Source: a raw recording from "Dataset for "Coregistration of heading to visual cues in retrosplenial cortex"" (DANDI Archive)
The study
The authors image calcium activity through a cranial window in posterior dysgranular retrosplenial cortex of awake, head-fixed mice, in local excitatory neurons or incoming axons, while heading relative to a cued wall changes. They ask how this cortex aligns the sense of heading with visual landmarks.

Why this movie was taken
It is one of many recordings across mice and rotation conditions, not chosen for its content. A motor turns the chamber (wall and floor) around female mouse SKKS090; the wall has one black cue on a noise pattern. This is the first rotation block, lit according to the protocol. Excitatory neurons express GCaMP6s (Slc17a7-Cre transgenic), brighter when calcium rises from firing. Single two-photon fluorescence panel, 1.36 µm per pixel (about 650 µm across). 150 frames, 0.4 s apart, 0-59.6 s. Heading starts at 266 degrees; full turns back to it end at 8.2, 16.4, 24.8, 33.1, 41.4, 49.8 and 58.0 s. Cue position is not recorded. Each frame averages four raw frames, lightly smoothed, with fixed contrast; sideways motion is corrected, but focus shifts and any bleaching remain. The picture may be rotated or mirrored.

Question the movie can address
Which cells change brightness, when, and does any change relate to heading across turns?

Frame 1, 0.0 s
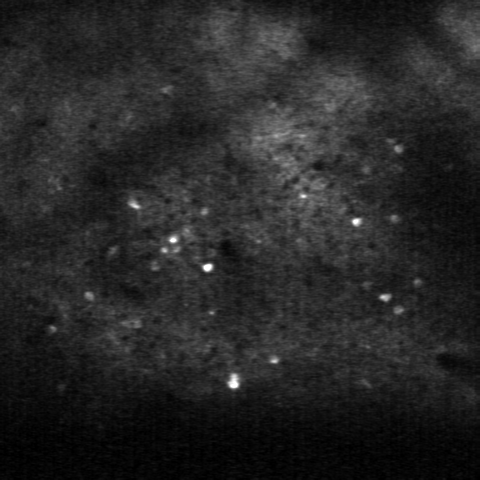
The tissue is the posterior dysgranular retrosplenial cortex of an awake mouse, where excitatory neurons combine visual landmark information with head-direction signals, known from other work to arrive largely through the anterior thalamus. Here the chamber turns around a head-fixed animal, so her semicircular canals should report no head rotation. Any heading-linked firing would have to come from the visual scene, the moving floor, or an internal heading estimate that these drive. Spikes open voltage-gated calcium channels, and GCaMP6s brightens as it binds the calcium; its decay takes a second or so, and at about 43 degrees per second that smears a response over tens of degrees of heading.

At this first moment about two dozen cell bodies stand out, a handful of them very bright, including a small cluster of neighbours, while most of the population is probably too dim to separate from the background. The diffuse glow between them is neuropil, the mixed signal of dendrites and axons, and it is patchy, with dark gaps that are probably vessels and unlabelled or indicator-poor cell bodies. One frame cannot tell recent firing from high resting calcium or heavy indicator expression. A heading-tuned cell should fade and brighten again at the same phase of each 8.3 s turn.

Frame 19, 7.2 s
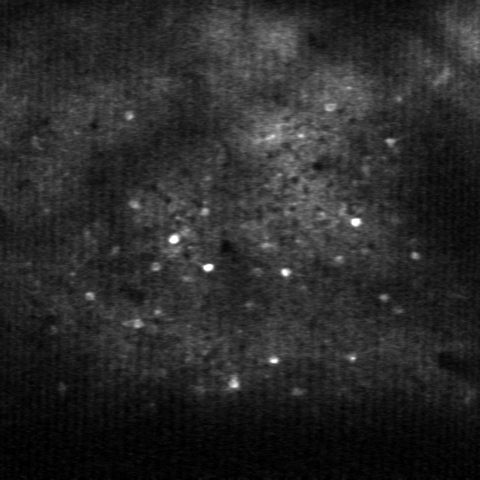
Different excitatory neurons fire at different moments of this first turn. Early on, one small source in the bright neuropil dims by nearly half within a second and is gone by about 3 s, while another above it brightens by 1.2 s and weakens slowly after 3.6 s. Of two adjacent cells near the tissue's edge, one dims as its neighbour brightens at 1.2 s, then that neighbour fades too. A cell that was dim at the start is lit from 3.2 s, a ring because GCaMP6s is largely kept out of the nucleus. Another starts to rise at about 3.6 s and climbs until 7.2 s, probably adding calcium with repeated spikes.

Neighbours moving in opposite directions against steady neuropil argue against a focus shift. Staggered firing is what cells with different preferred headings would produce, but spontaneous activity or changing arousal could produce it too. One cell stays bright throughout, suggesting sustained firing or high baseline fluorescence. The turn is not yet complete, so repetition remains untested.

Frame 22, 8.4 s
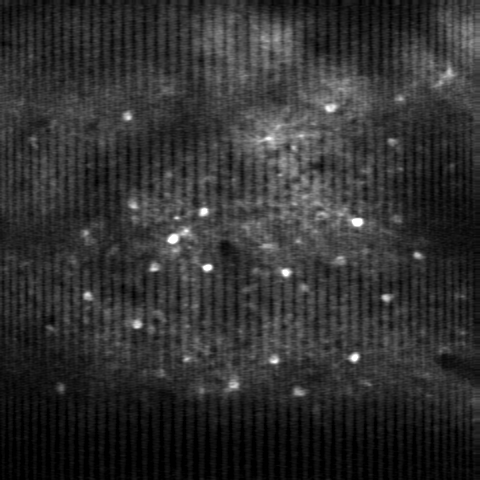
As the first turn closes at 8.2 s, the brain probably moves in depth, perhaps because the mouse shifts her body, so not every brightening now reports firing. In other head-fixed mice, bouts of running come with axial brain shifts of several micrometres (PMC7318612). Between 7.6 and 8.4 s the neuropil brightens by about a quarter, many scattered cells brighten with it, and the speckled neuropil gives way to fine, branching processes that are probably dendrites. A rise in calcium across many axons and dendrites at once, for example from arousal, could add to the shared brightening. One cell changes from a dim ring to a filled disc, as it would if the plane slid from its nucleus to its cytoplasm. The striping is instrumental and adds uncertainty to the dimmer cells.

Few changes separate cleanly from this. A cell near the lower margin of the labelled tissue is still dim at 7.6 s and jumps at 8.0 and 8.4 s, together with the texture. A mid-field cell brightens at 7.6 to 8.0 s, then fades, which fits a calcium signal better. Another, beside the bright cluster, jumps only at 8.4 s and could be firing or focus. Synchronous brightening as the start heading returns is therefore weak evidence for heading tuning; later turns must repeat it.

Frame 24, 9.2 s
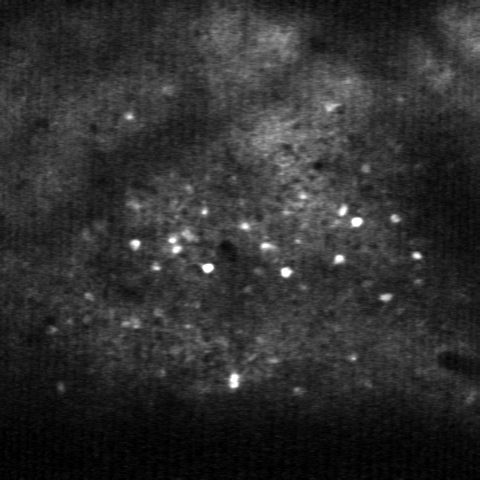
The imaged plane probably keeps sliding away from its starting depth, sweeping past one layer of excitatory neurons and then another. A first set, including cells near the lower margin and the left edge, peaks at 8.4 s and dims by 9.2 s; a second set around the mid-field, nearly invisible at 8.4 s, peaks at 9.2 s. The fine dendritic processes fade and a grainy neuropil with small dark holes shows instead, but its pattern at 9.2 s resembles the first turn's least of all so far, so this is not a return. Losing that much signal within 0.8 s is fast for GCaMP6s decay, so focus probably explains much of the exchange. The neuropil is still brighter than before the shift, so a shared rise in activity could contribute. Several cells stay bright throughout, which suggests a shift of only micrometres, although the brightest are at the display limit and could hide a change.

At the lower edge, two touching cells brighten, the upper one most. If they are active near 1 s into the turn because of heading, a later turn should repeat it; but they brighten in step with the second set, so the shift alone could do this.

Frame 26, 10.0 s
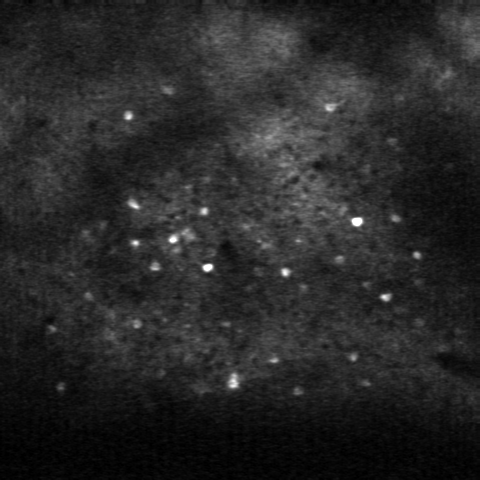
The brain probably begins to resettle in depth, so the group of excitatory neurons that appeared by 9.2 s is lost again. Several mid-field cells, and one member of the left-hand cluster, fade through 9.6 s and are faint or nearly gone by 10.0 s. The neuropil falls by about a quarter from its peak and its grain weakens. Its pattern has only started to come back toward that of turn one, so the return is slower than the fast departure at 8.0 to 8.8 s. Calcium clearance after a shared burst of activity would also fall more slowly than it rose, so both may contribute.

An elongated cell above the left-hand cluster brightens against this trend; it could be firing or coming into focus. The cluster's other bright member and a very bright cell nearby hold steady.

The touching pair at the lower edge dims by 10.0 s, the upper cell more. A fade here loosely resembles turn one, but with so many cells fading together it adds little evidence for heading tuning.

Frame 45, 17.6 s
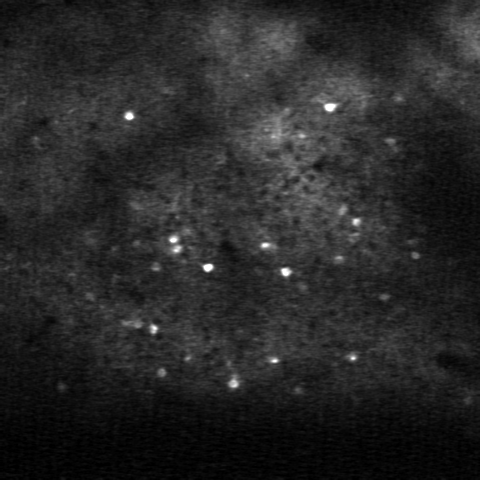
Individual excitatory neurons probably dominate the signal again: the neuropil holes and the dark gap near the bright cluster look fairly constant, while cells rise and fall separately. The neuron at the upper right of the labelled tissue is dim until 12.8 s, strengthens at 13.6 s, slips back, then jumps at 14.8 s and stays intense, when a short process, probably a dendrite, shows beside it; repeated spiking is the likely cause. A lower-left cell emerges at 15.2 s and keeps climbing, and one member of the left-hand cluster rises by 16.4 s. Meanwhile the brightest cell on the right dims steadily from 10 s and has lost about half its signal by 17.6 s.

A small source in the bright neuropil lights from 12.4 to 15.6 s, then fades as the turn closes. It is the source that was lit early and through the middle of turn one, so its timing within the turn has not repeated closely. One mid-field cell dims from 10 s, is low from 12.4 to 15.2 s and recovers by 16.4 s, near the start heading where it was also bright at the close of turn one, making it a candidate for the next turn.

The lower-edge pair weakens the earlier hint of heading locking: about 1.2 s into turn three, the upper cell is faint, though both were bright near that phase last time.

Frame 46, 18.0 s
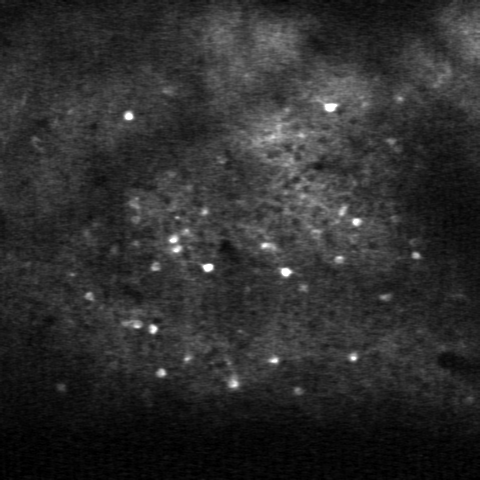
The brain probably shifts a little in depth again, so most of the brightening in this 0.4 s step need not mean that neurons fired together. Several faint or invisible excitatory neurons appear at once, including one between the left-hand cluster and the bright neuropil, a few around that cluster, and others toward the lower left. In the same step the neuropil brightens by about 15 percent, its grain sharpens and its small holes become more distinct. Calcium entry into separate neurons would not sharpen all of these together, although a brief arousal-driven rise across many cells and their processes could add to it.

The upper-right neuron's fine process, probably a dendrite, also becomes clearer. The brightest cells seem unchanged, but they sit at the display limit and say little about the size of the shift.

This looks like a weaker form of the episode that began at about 8.0 s, just as turn one closed; this one comes 1.6 s into turn three. The two do not share a phase of the turn, which argues against a strict link to heading, but recurring shifts could still mimic tuning.

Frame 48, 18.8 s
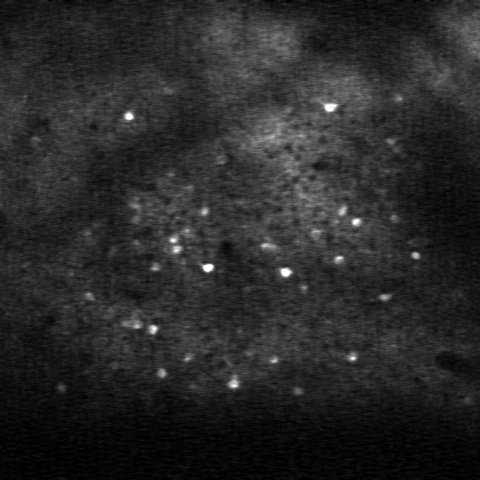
The brain probably is drifting back in depth, more gently than the shift at 18.0 s, so most of this dimming need not mean that neurons fell silent. The neuropil loses most of its extra brightness and its fine texture softens over 0.8 s. Several excitatory neurons weaken with it, including the left-hand cluster pair, an elongated mid-field cell and cells toward the lower margin. A falling shared neuropil signal, for example from declining arousal, could contribute. Most cells that appeared at 18.0 s remain visible, unlike the near-complete loss at 10.0 s.

A few neurons go against the trend: one at the lower right brightens slightly, as does a small cell above the left-hand cluster. Either could be firing or entering focus.

The upper member of the lower-edge pair stays as dim as it was before the shift while its partner stays bright. It was intense about 1 s into turn two but not at any point so far in turn three, which further weakens the case for heading locking.

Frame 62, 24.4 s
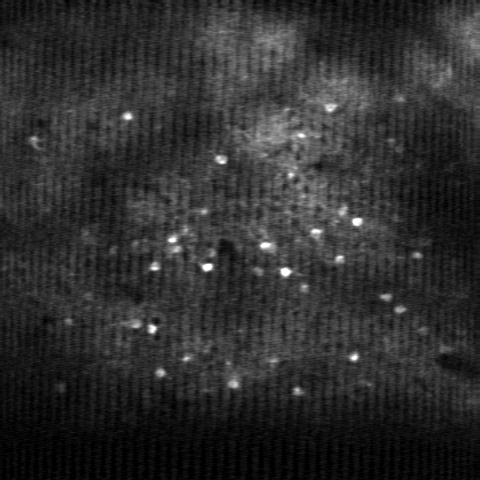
Individual excitatory neurons again fire at different times within turn three. The small source in the bright neuropil flickers up at 20.0 s, peaks near 22.4 s and is fading at 24.4 s. It was lit at a similar phase, about 4 to 7 s into the turn, in turn two, but in turn one it was already bright from about 1 s. It has therefore been active in every turn with a loose and shifting window, which makes it at best a weak tuning candidate.

The upper-right neuron argues against tuning: it fades over several seconds and stays dim at the phase when it was intense in turn two. A cell on the right rises from 19.6 s to about 22 s, then weakens, as a spike burst and slow GCaMP6s decay would produce.

An isolated ring-shaped cell near the bright neuropil brightens from 22.8 s. At 24.4 s, just before the start heading, the neuropil brightens by nearly a fifth in one step, and the elongated mid-field cell, several neighbours and cells at the lower margin strengthen together. That suddenness resembles the starts of the episodes near 8.0 and 18.0 s, so another depth shift, a shared arousal-linked rise, or both explain the group better than tuning does.

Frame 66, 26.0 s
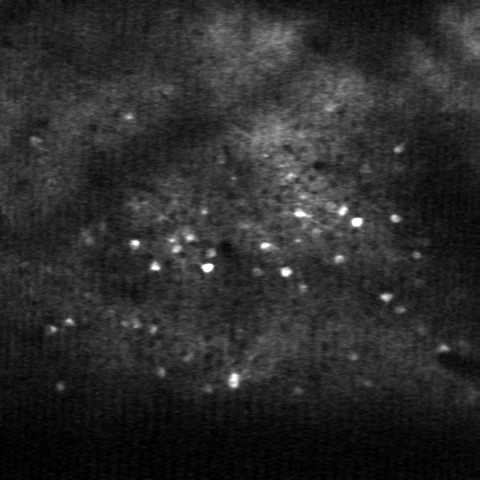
The brain probably completes a depth shift that began at 24.4 s, just before turn four, exchanging one set of excitatory neurons for another. From 24.8 to 26.0 s, cells at the upper left and lower margin fade, while others appear at the lower left, along the right side and beside the left-hand cluster. The neuropil pattern moves away from that of turn three and comes to resemble the one seen at 9.2 s, and many of the same cells light again. Reaching the same plane twice would explain this; a recurring shared burst of firing could add to it. The most intense central cells appear unchanged, but they are at the display limit.

The isolated ring-shaped cell declines steadily, and a small neuropil source is nearly gone by 25.6 s; both losses run in step with the shift, so they need not be calcium clearance. A cell above the cluster brightens until 25.2 s, then weakens. An elongated cell below the bright neuropil appears at 25.6 s with a thin process, probably a dendrite, by firing or entering focus; it was not visible in the similar plane at 9.2 s, which favours firing.

The lower-edge pair is bright at 26.0 s, about 1.2 s into the turn, near its turn-two phase. But both bright episodes coincide with shifts to the same plane, and the pair did not brighten in turn three, so brain movement explains them more simply than heading tuning.

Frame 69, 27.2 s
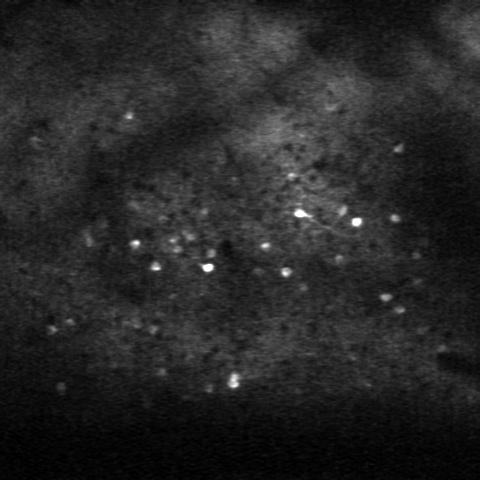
The elongated excitatory neuron below the bright neuropil stands out against a general dimming. After a slight dip at 26.4 s its cell body brightens at 26.8 s and stays intense, while its process, probably a dendrite, becomes traceable for tens of micrometres. Repeated spikes that backpropagate could load soma and dendrite with calcium together. A plane sliding onto the cell's long axis could do the same.

The brain probably is drifting in depth again: neuropil speckle softens, a ring-like neuropil profile around a dark centre sharpens, and many neurons weaken over the same second. They include the left-hand cluster's smaller members, a cell near the elongated neuron and others at both lower sides. Calcium decay after shared activity could contribute. The brightest central cells largely persist.

In the lower-edge pair, the upper cell dims more than the lower by 27.2 s, 2.4 s into turn four. This loosely repeats turn two, but the wider fading makes it weak evidence for heading tuning.

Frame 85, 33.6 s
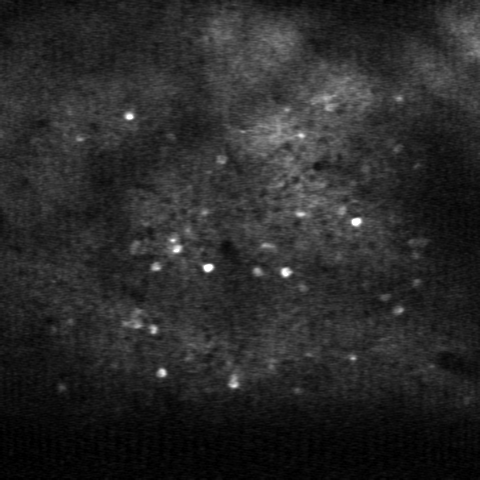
Individual excitatory neurons change at different times through the rest of turn four. The elongated neuron's process loses about half its brightness by 28.0 to 28.4 s and sinks toward the background over the next two seconds, while its cell body looks intense and visibly dims only after about 30 s. Thin dendrites clear calcium faster than somata, but the cell body sits at the display limit until then, so its own early decay may be hidden, and a small depth change could also have dimmed the process.

The small source in the bright neuropil lights again, rising from 31.2 s and peaking near 32.4 s, about 7.6 s into the turn. It has now been lit in four turns, but anywhere from 1 to 8 s into them, so any heading tuning is loose. Fine processes around it sharpen too, so focus may contribute. The isolated ring-shaped cell re-emerges by 31.6 to 32.4 s, near its turn-three phase, and becomes a second candidate.

An upper-left cell brightens from about 29 s and is strong by 30.4 s, the left-hand cluster strengthens, and a lower-left cell climbs through 33.6 s, while others dim. The first two had faded during the shift at 25 to 26 s, so slow resettling of the brain could restore them as well as firing. The lower-left cell's late, steep climb against steady neuropil is more likely spiking. No abrupt shift marks the turn's close at 33.1 s.

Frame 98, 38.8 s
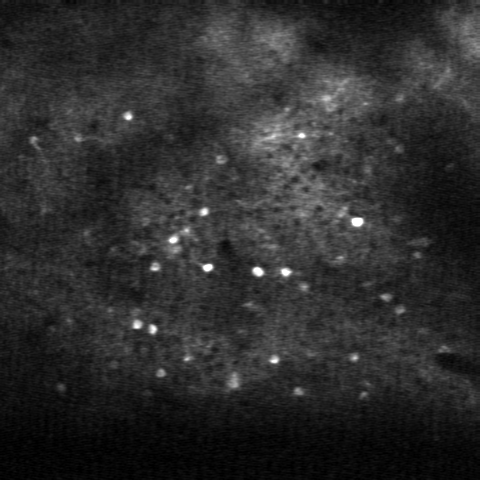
One excitatory neuron near the centre probably fires repeatedly through the middle of turn five. It is dim until 35.2 s, clearly brighter by 36.4 s, and intense by 38.8 s, 5.7 s into the turn. Its bright right-hand neighbour loses about half its signal by 36.8 s and recovers fully by 38.0 s, so the pair briefly moves in opposite directions. A lower-left cell stays bright through 36.0 s, halves by 36.8 s and does not recover, as calcium clears once firing slows.

The brain probably moves slightly in depth meanwhile. From 36.0 to 37.2 s one member of the left-hand cluster nearly vanishes along with the neighbour's dip, and both are back by 38.0 s. The central neuron climbs through this swing, which favours calcium, although its first steps coincide with it. At 38.8 s, in one step, the neuropil brightens by about 15 percent, cells along the lower margin appear and a thin upper-left process shows. This looks like the start of another episode of the kind seen near 8 and 24 s, but well before the turn closes.

The bright-neuropil source is lit from about 36 s and strongest near 36.8 s, about 4 s into the turn; it dips at 38.0 s as the swing reverses, so its tuning stays uncertain.

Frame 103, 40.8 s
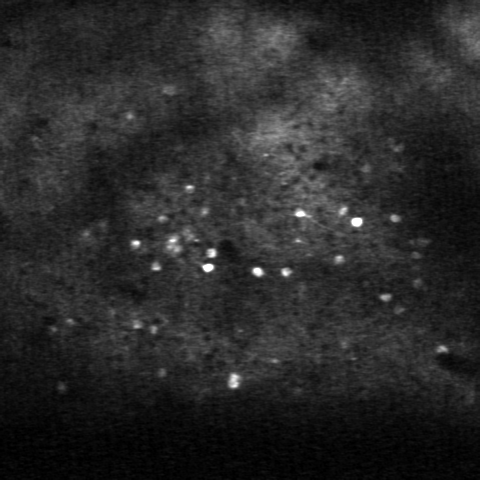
The brain probably completes the depth shift that began at 38.8 s, the same kind of excursion as in turns two and four, while one excitatory neuron fires through it. From 38.8 to 40.0 s, upper-left and lower-margin cells fade while others emerge around the left-hand cluster and on the right, in much the same order as before. The neuropil stays nearly a fifth brighter until 40.0 s, so shared activity may be involved too. Below the bright neuropil, the elongated cell of turn four is faint at 40.0 s and intense by 40.8 s, with a thin process, probably a dendrite, traceable for tens of micrometres. Many neighbours are dimming in that step, which favours calcium entry. It lights about 0.6 s before the turn closes; in turn four it lit 0.8 s after the turn began, so the headings are roughly alike, but each time a shift came one to two seconds earlier.

A cell between the vessel-like gap and a very bright neighbour climbs from 39.2 s and steps up at 40.8 s; as it rises with the shift, focus is possible.

The bright-neuropil source fades over about 2 s as the plane moves, as it did at 25 s, so calcium clearance and focus are equally possible. The lower-edge pair sharpens and brightens about 7 s into the turn, not near 1 s, again with a shift, weakening its case for heading locking.

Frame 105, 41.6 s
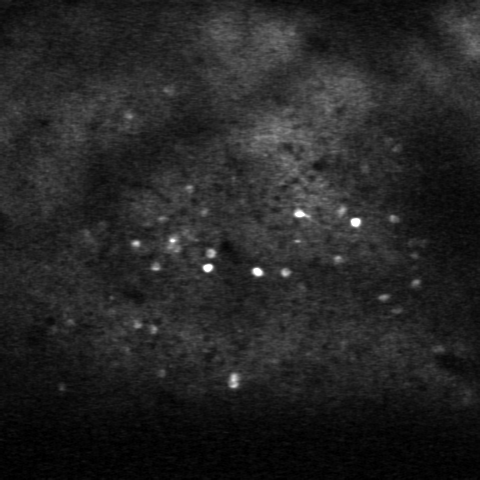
The elongated neuron below the bright neuropil keeps high calcium in its cell body as turn five closes at 41.4 s. Its dendrite-like process is clearest at 41.2 s and about a third fainter at 41.6 s, though still faintly traceable beyond the stub near the soma. The cell body is at the display limit, so a simultaneous fall there could not be seen. One fainter frame is not enough to say that the process clears first; a small tilt out of the plane would do the same.

Around it many excitatory neurons weaken together: the cell above the left-hand cluster, the cluster's smaller members, a cell at the lower right and the cell beside the vessel-like gap. The neuropil also dims and softens, so the brain is probably resettling in depth while shared calcium decays. The fall beside the gap so soon after its rise makes that rise less secure as firing.

One cell on the right rises steadily against this trend, probably by spiking. It was last bright at about 1 to 2.5 s into turn one and not near the start of the turns between, so a preference for the start heading is unlikely.

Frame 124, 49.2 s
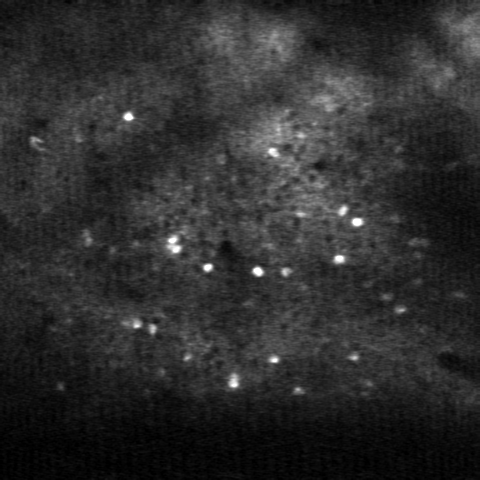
Slow calcium clearance in some excitatory neurons overlaps with new activity in others through turn six. The elongated neuron's process is clear again at 42.0 s and traceable to 42.8 s; its cell body stays intense until about 45 s, dips, partly recovers at 46.8 s, then declines. That is slow for GCaMP6s after a single burst, so tapering or renewed firing, or drift, probably contributes. The cell beside the vessel-like gap fades by 44.8 s. Its neighbour, bright since the first frame, loses more than half its brightness by 47.6 s and is bright again at 49.2 s, so it is not constantly active or constantly in focus.

An upper-left neuron climbs from 44 s, fastest at 45.6 to 46.8 s, and stays intense. Its rise in turn four came at a similar phase, but both followed a loss during a depth shift, so resettling is an alternative to tuning. The central neuron stays at the display limit for the whole interval, through nearly every heading, which rules out narrow heading tuning. The bright-neuropil source is lit from 43.2 to 48.8 s, about 2 to 7 s into the turn, a wider window than before. A separate neighbour just below it, dark until 46 s, peaks at 49.2 s as the first fades.

In the last step, at 49.2 s, the neuropil brightens by about a fifth and many dim cells appear, so another depth shift probably begins here, 0.6 s before the turn closes.

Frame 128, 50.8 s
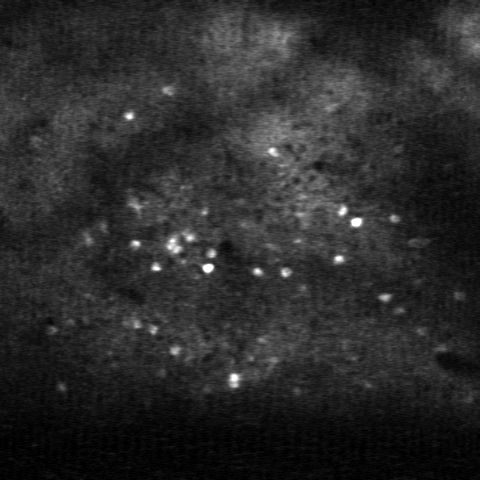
The brain probably shifts in depth just before turn seven begins at 49.8 s, the fourth large excursion of this kind, and the neuropil pattern again comes to resemble those near 9, 26 and 40 s. The neuropil, about a fifth brighter since 49.2 s, starts to dim after 50.0 s. The lower bright-neuropil source dims at 49.6 s while thin processes sharpen beside it, and it recovers by 50.4 s, an excursion too quick for GCaMP6s clearance and reloading. Meanwhile several excitatory neurons appear around the left-hand cluster and persist, whereas lower-margin cells and the upper-left process peak at 49.6 s and fade by 50.8 s. One set gives way to the other in the same order as in the earlier excursions, as a plane sweeping past two depths would show.

A bright central neuron declines from 49.6 s beside a fairly steady neighbour, which fits calcium clearance. The cell beside the vessel-like gap climbs from 50.0 to 50.8 s, but it also rose with the excursion near 40 s, so focus is likely.

The lower-edge pair dims, then both cells are bright by 50.4 to 50.8 s, about 1 s into the turn, as in turns two and four. Each time, and near 40 s at a different phase, the same exchange of cells accompanied it, so brain movement explains the pair better than heading tuning.

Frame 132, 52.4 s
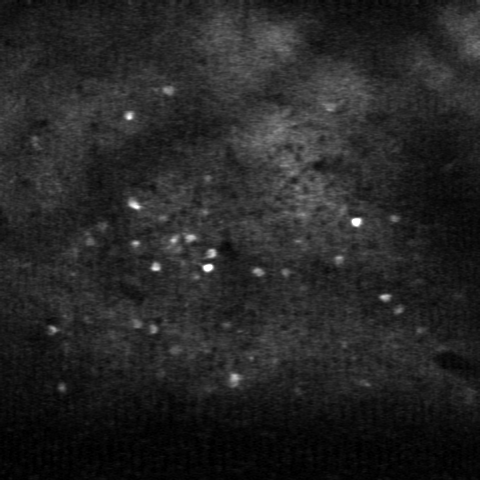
The brain probably continues to resettle, with a small abrupt step between 51.2 and 51.6 s, about 1.5 s into turn seven, and many excitatory neurons settle at lower brightness afterward. Two left-hand cluster members, a right-hand cell beside its intense neighbour and a lower-left cell all dim by a third or more in this step, too synchronously for independent calcium clearance. The lower bright-neuropil source also fades, but gradually from 50.8 s. The neuropil as a whole barely steps, so this is much smaller than the shift at 49.2 s. The steadier fading of two central neurons through 52.4 s fits GCaMP6s decay, though the neuropil keeps dimming too, so falling arousal or continuing drift could add to it.

The elongated cell above and left of the cluster goes the other way, changing from a blurred profile to a compact, intense soma. It is the cell that rose about 1.8 s into turn two, but the sharpening suggests it entered focus, and it did not rise during the similar excursions near 26 and 40 s. The cell beside the vessel-like gap also strengthens at 51.6 s, then slips.

The lower-edge pair fades by 52.4 s, 2.6 s into the turn, as in turns two and four. The wider exchange still favours brain movement over heading tuning.

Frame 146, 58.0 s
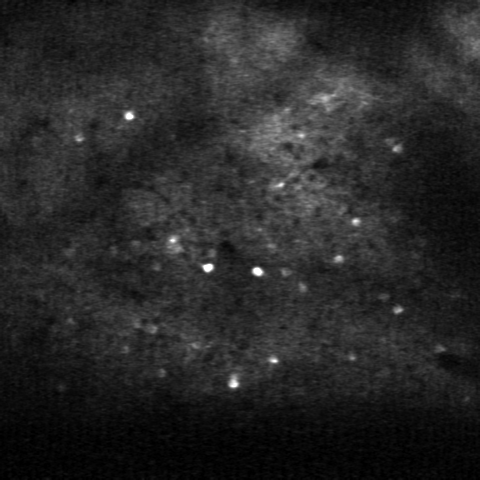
A second set of excitatory neurons probably takes over late in turn seven, partly by firing and partly as the brain finishes resettling. The elongated cell above the left-hand cluster fades over about 3 s, as do the cell beside the vessel-like gap and other cluster neighbours; calcium clearance fits, though slow drift could carry the group away.

A central neuron dims to 54.4 s, then climbs from about 55.2 s to intense by 57.2 s while its right-hand neighbour stays faint, which favours spiking. It is the central neuron of turn five, and both rises fall in the middle to late turn. But between them it stayed intense for more than a full turn, so heading alone cannot set its firing. A cell on the right also rises steeply at 55.2 to 56.0 s, having been weak at that phase in earlier turns.

A source in the bright neuropil lights by 54.0 s, about 4 s into the turn, and stays lit. It is a third source, nearly dark in most earlier turns, so it adds no repeat to the others' timing. The familiar source above it returns only at 56.0 s, 6.2 s into the turn, once the excursion has settled; it has been dark during each large depth shift, so its window partly reflects when its plane is in view. Lower-margin cells and fine processes emerge near the end, but no abrupt shift accompanies the turn's close.

